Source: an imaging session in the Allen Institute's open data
# The picture on the screen sets the level of inhibitory activity in the visual cortex of a running mouse

A picture flashed for a quarter of a second might be expected to give visual cortex a brief push, after which activity returns to where it was. The inhibitory neurons of this mouse had no single level to return to. As a picture repeated, most of them settled within a few seconds at a level that depended on that picture, and the differences persisted through the grey intervals between flashes. In fluorescence, the distance between the lowest and highest levels was about four times the response to a repeated flash. Allowing for the sluggishness of calcium, which blunts brief responses, it was one to two times.

The order of the levels was a second surprise. The pictures that roused the inhibitory cells fastest left them least active. The same pictures made the mouse brake on its running disc, although it almost never reported a change in time to earn a reward.

## The cells and the experiment

Inhibitory neurons in the cortex fall into a few families. Parvalbumin cells restrain the cell bodies of excitatory neurons, and somatostatin cells restrain their dendrites. VIP cells, which are commonest in the upper layers, mainly inhibit somatostatin cells and are inhibited by them in return. Layer 1 holds further types that supply slow, diffuse inhibition. In this five-month-old female, a calcium indicator, jGCaMP8s, was targeted to all the families at once. The recording therefore shows how they behave together, but any family name given to a cell below is an inference.

The session followed 586 cells in primary visual cortex for 75 minutes. They lay in eight stacked planes, each 400 µm wide, at nominal depths of 34 to 314 µm, which spans roughly layers 1 to 3. Each plane was sampled about 9.5 times a second. Activity is given as percentage change in fluorescence (ΔF/F), and differences in it as points.

For an hour, one of eight natural pictures, matched in mean brightness, flashed for 250 ms every 750 ms. After typically nine seconds another picture took over, and a prompt lick earned water. At this stage of the protocol the pictures should be familiar from training. On 192 occasions a flash was omitted. Five minutes of grey screen came before and after the task, and ten showings of a 30-second film ended the session. The mouse ran for 98% of the task, at a median of about 20 cm/s, so this is a description of cortex during locomotion.

## Each picture has a standing level

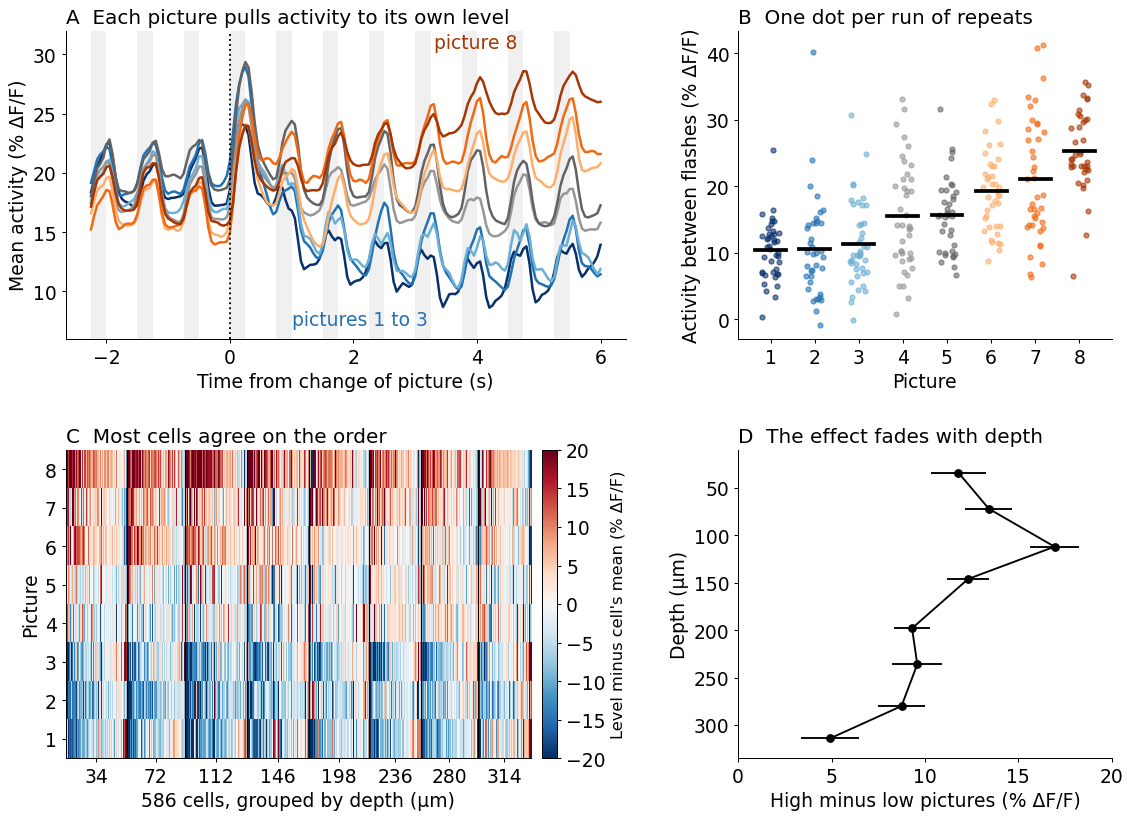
The pictures are numbered here by the activity they left in the grey between flashes, although the lowest three were practically tied. Three to ten seconds into a run of repeats, the average cell sat at 10.5% ΔF/F for picture 1 and 25.3% for picture 8. A repeated flash added only 3.5 points on top. The three low pictures and the three high ones differed by 10.9 points, and the same pictures made up each trio in both halves of the hour.

The fluorescence moved gradually, with a time constant of about 2 seconds (plausible range 1.5 to 3.1). Low and high pictures were 4 points apart after the second flash and had separated fully by the fifth. They were still as far apart 15 seconds after the change. Slow calcium accounts for at least half of this lag, so the underlying firing probably shifted with a time constant of a second or less.

Most cells agreed on the order. In 73% the level was reliably greater for the high pictures, and in only 5% was it reliably the other way round. Half of all the cells reached their maximum with picture 8. The difference was largest at 112 µm, where it reached 17 points, and it shrank to 5 points at 314 µm.

Movement explains little of this. Once a picture was established, the mouse ran at 19 to 21 cm/s whichever it was. Picture identity predicted 31% of the variation in level from one run of repeats to the next, against less than 10% for running, licking and elapsed time together. When the mouse neither braked nor licked, the difference was still 9 points, although only 13 such runs involved low pictures. Stray light from surrounding fibres is not the whole source either: with all of it subtracted, 65% of cells kept the effect.

Blood flow is a harder rival. Visual stimulation dims even fluorescent proteins that do not sense activity, by amounts that can rival real population signals (Yogesh and colleagues, 2025), and here the tissue between the cells was about 6% dimmer with the low pictures at every depth. But the population effects described in that study were on the order of one point. The effect here was about ten times larger, ran in opposite directions in cells of the same plane, and was only about 3% in the 40 steadiest bright cells, which a general dimming should not spare. Most of it is probably neural.

## The fastest pictures leave the lowest level

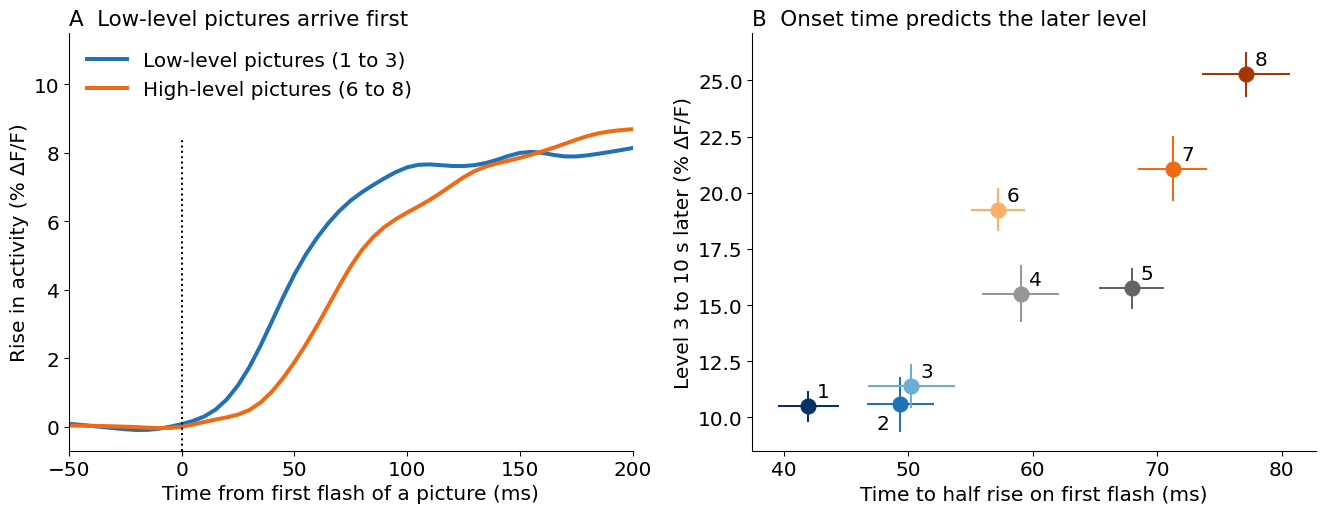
On the first flash of a new picture, before its level had formed, the population rose halfway to its early peak in 42 ms for picture 1 and in 77 ms for picture 8. These times come from averaging many flashes, and their differences are more trustworthy than their absolute values. Across the eight pictures, onset time predicted the level reached seconds later with a correlation of 0.90. Repeated flashes gave nearly the same order of onsets, in both halves of the hour.

The size of the response to a repeated flash predicted nothing (correlation −0.15). Depth had little bearing on timing: the eight planes responded within 15 ms of each other, in no order from top to bottom.

In the visual system generally, high contrast and coarse structure shorten response latency. A reasonable guess is that pictures 1 to 3 deliver the most abrupt input to this patch of cortex, and that each volley leaves behind a suppression that outlasts the half-second of grey and accumulates. Why should strong input leave inhibitory cells quieter? VIP cells are known to prefer low contrast and to be suppressed by high contrast (Millman and colleagues, 2020). Inhibitory cells also depend heavily on local excitation, so much that stimulating them can paradoxically lower their firing (Sanzeni and colleagues, 2020). If abrupt pictures depress the excitatory network, most inhibitory cells should sink with it.

On this reading, a low standing level marks a quieter circuit as a whole, and need not mean that excitatory cells have been set free. Neither the excitatory cells nor the contrast of the pictures could be measured here, and the correlation rests on eight pictures.

## The pattern across cells switches on the first flash

Beneath the shared rise and fall, each cell had preferences of its own. The pattern of fluorescence across cells during the grey interval identified the current picture 99.8% of the time, in stretches of the session not used to learn the patterns. Chance is 12.5%, and the population average alone managed only 19%. At the end of an omission, about a second after the picture was last visible, the pattern still identified it 91% of the time.

Much of this persistence is simply calcium, which outlasts the spikes that admit it. Cells that lost their drive during an omission faded with a time constant of about 0.8 seconds, slow enough to carry a pattern across a gap. Discounting that decay gives a noisier estimate of firing, which identified the picture in about 80% of ordinary gaps and 40% of omissions. What remains could be firing that outlasts the picture, or calcium that clears more slowly in some cells.

The same lag makes an old picture seem to linger under a new one. During the first new flash, the fluorescence still matched the old picture on 88% of changes, while the increment that this flash added identified the new picture on 97%. With the decay discounted, the whole pattern matched the new picture on 96% of changes and the old one on 1%. The cells therefore appear to take up a new picture at once. This fits earlier work on the task, which proposed that the trace of the previous picture is held by adaptation rather than by continued firing (Hu and colleagues, 2021).

## Gap cells above, more flash cells below

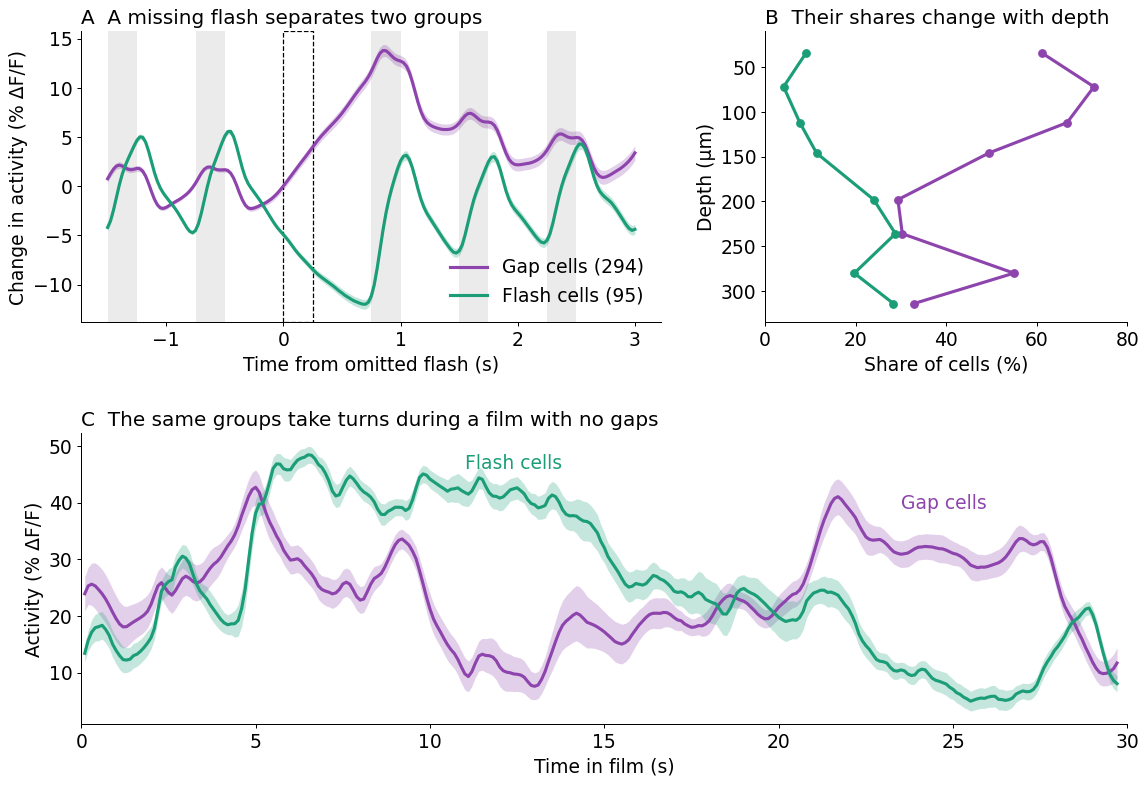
An omitted flash split the population. In 294 cells, half of the total, activity climbed through the prolonged grey, by 11 points on average. In 95 cells, or 16%, it fell, by 9 points. Call these gap cells and flash cells. The remaining third did neither reliably, and the two groups are best seen as ends of a continuum. A cell's position on it was stable between the first and second halves of the omissions (correlation 0.91).

The groups also took turns within every ordinary cycle. Gap cells gave a small early response that peaked about 0.1 seconds after flash onset, dropped to a trough at about 0.45 seconds, and then began to climb. Flash cells kept rising throughout the picture and peaked at 0.3 seconds.

In the top three planes, 67% of cells were gap cells and 7% were flash cells. From 198 µm down, the shares were 37% and 25%. The trend was not smooth, since gap cells made up 55% of the plane at 280 µm. Gap cells carried the standing level most strongly, with 14 points between high and low pictures against 5 in flash cells.

Identified VIP cells are known to ramp up between familiar pictures and during omissions (Garrett and colleagues, 2020), so many gap cells are probably VIP cells. Half of all inhibitory neurons is too many for that family alone. Other upper-layer types probably join in, and active cells are also easier to detect. Flash cells are plausibly somatostatin and parvalbumin cells, and their peak is well timed to cause the trough in the gap cells. They cannot easily account for the standing level, however. If they imposed it, they should be most active during the low pictures, and only 15 of the 95 reliably were.

## Gap cells need no missing flash

The climb during an omission looks like a signal that something expected has failed to happen. Much of it seems to be a plainer recovery from suppression. Cells that climbed in ordinary gaps were the ones that climbed in omissions (correlation 0.68 across cells). During the minutes of blank screen, when no flash was due, 82% of gap cells were more active than in the neighbouring minutes of the task, compared with 26% of flash cells. The preference for grey was much clearer after the task (87% of gap cells) than before it (56%), so the animal's state probably contributes. The climb also depended on which picture had gone missing. It reached 18 points after picture 1, the fastest picture, and about 10 after the others.

The film showed the same division without any gaps, most clearly in two stretches. From 10 to 15 seconds into it, flash cells averaged 40% ΔF/F and gap cells 14%. From 22 to 27.5 seconds they traded places, at 9% and 32%. The reversal occurred on all ten showings, at similar running speeds. A cell's response to a missing flash thus reflects a broader preference among visual conditions, perhaps for weak over strong input. Electrical recordings in this task likewise found that firing in visual cortex ramps straight through an omission without a distinct response to it (Nitzan and Buzsáki, 2025).

The climb did steepen, from about 6 points per second early in the gap to 15 during an omission. But it had nearly reached that rate by the time the flash was due, before any absence could be noticed. Recovery may still not be the whole story, since pictures 2 and 3, despite their low standing levels, were not followed by an unusually large climb. With only one flash rhythm in the session, a delayed recovery cannot be told apart from a learned sense of timing.

## Upper gap cells fluctuate together across the field

The cells also fluctuated together in ways that pictures, running speed and licking did not explain. In these leftover fluctuations, the average pair had a correlation of 0.17. Distance mattered little: within a plane, the figure was 0.23 for cells less than 50 µm apart and 0.18 for cells more than 300 µm apart. Depth mattered more, with 0.27 among the top three planes and 0.12 among the deepest two.

For gap cells, group membership outweighed proximity. In the upper four planes, two gap cells more than 300 µm apart correlated at 0.27, whereas a gap cell and a flash cell within 100 µm of each other horizontally correlated at 0.07. With all surrounding fluorescence removed, these figures became 0.19 and zero. Flash cells were less united, correlating with each other at only 0.14. The groups were intermingled, and neighbours belonged to the same group no more often than chance.

Upper gap cells therefore behave like one sheet with a common input, which might be neuromodulation or feedback arriving through layer 1. The cells that followed the shared fluctuation most closely also tended to be those most moved by the pictures (correlation 0.54), so pictures and internal state may act through the same route. The two groups were not a simple seesaw. Stimuli could push them apart, but their averages otherwise tended to rise and fall together (correlation 0.51, or 0.23 with all surrounding fluorescence removed).

## Changes were registered but rarely rewarded

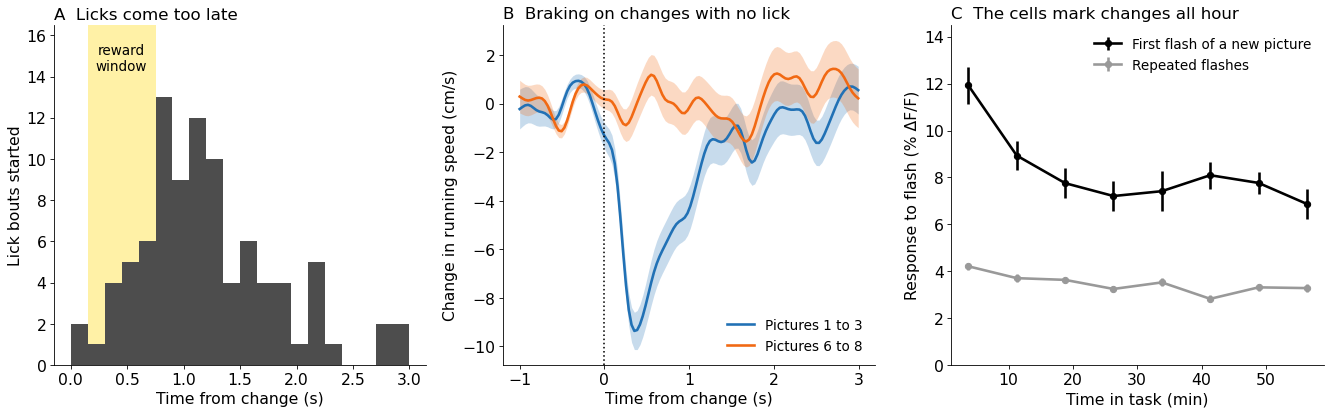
By the task's own score the mouse failed, earning water on 17 of 311 changes. It was nonetheless noticing some of them. On 48 changes it began licking between 0.75 and 1.5 seconds afterwards, just after the reward window had closed. That is 15% of changes, against 4% after comparable repeats. Licks within 1.5 seconds followed 44% of changes in the first 23 minutes and only 8% thereafter.

Its legs responded even when its tongue did not. On changes with no lick, the mouse slowed by 6.9 cm/s if the new picture was one of the three fast, low-level ones. It did not slow at all, on average, for the three high-level pictures. Braking peaked about 0.4 seconds after the change and was largely over within two seconds. The fast pictures also drew licks twice as often, on 31% of changes against 15%. They may simply be the most noticeable ones, affecting cortex and behaviour in parallel.

The inhibitory cells marked changes regardless. A new picture evoked 8.2 points, more than twice the response to a repeat, and the response had settled at the repeat value by the third flash. The enhancement was reliable in 81% of cells, or 50% with all surrounding fluorescence removed. It was about the same whether the mouse licked or not (8.8 against 8.0 points), and it was no larger for the pictures that caused braking. The likeliest source is a fresh set of inputs that the previous picture had not adapted. The failure to earn rewards probably arose beyond this circuit, in motivation or the timing of action.

Over the hour, the response to a change shrank from 10.4 points in the first 15 minutes to 7.5 thereafter, while the response to repeats went from 4.0 to 3.3. The focus drifted by 7 to 15 µm during the session, but the decline was just as large in the steadiest planes. It may reflect early habituation, or the mouse's waning interest in the task. The standing levels and the omission climb did not weaken.

## What remains open

This is one session in one mouse that ran constantly and mostly ignored the spout. Within it, the upper inhibitory network combined a fast response to each flash with a slower setting, of comparable or greater size, that depended on which picture was being repeated. The largest unknown is the pupil, for which no measurements were available. A picture could change arousal, gaze or the light reaching the retina over just these time scales, and so set the level from outside the cortex. The link to onset time favours a cause in the visual input, but does not say where along the pathway the slow change happens. Showing one picture at several contrasts, while following the pupil and the excitatory cells, would test whether faster input really leaves a quieter cortex.

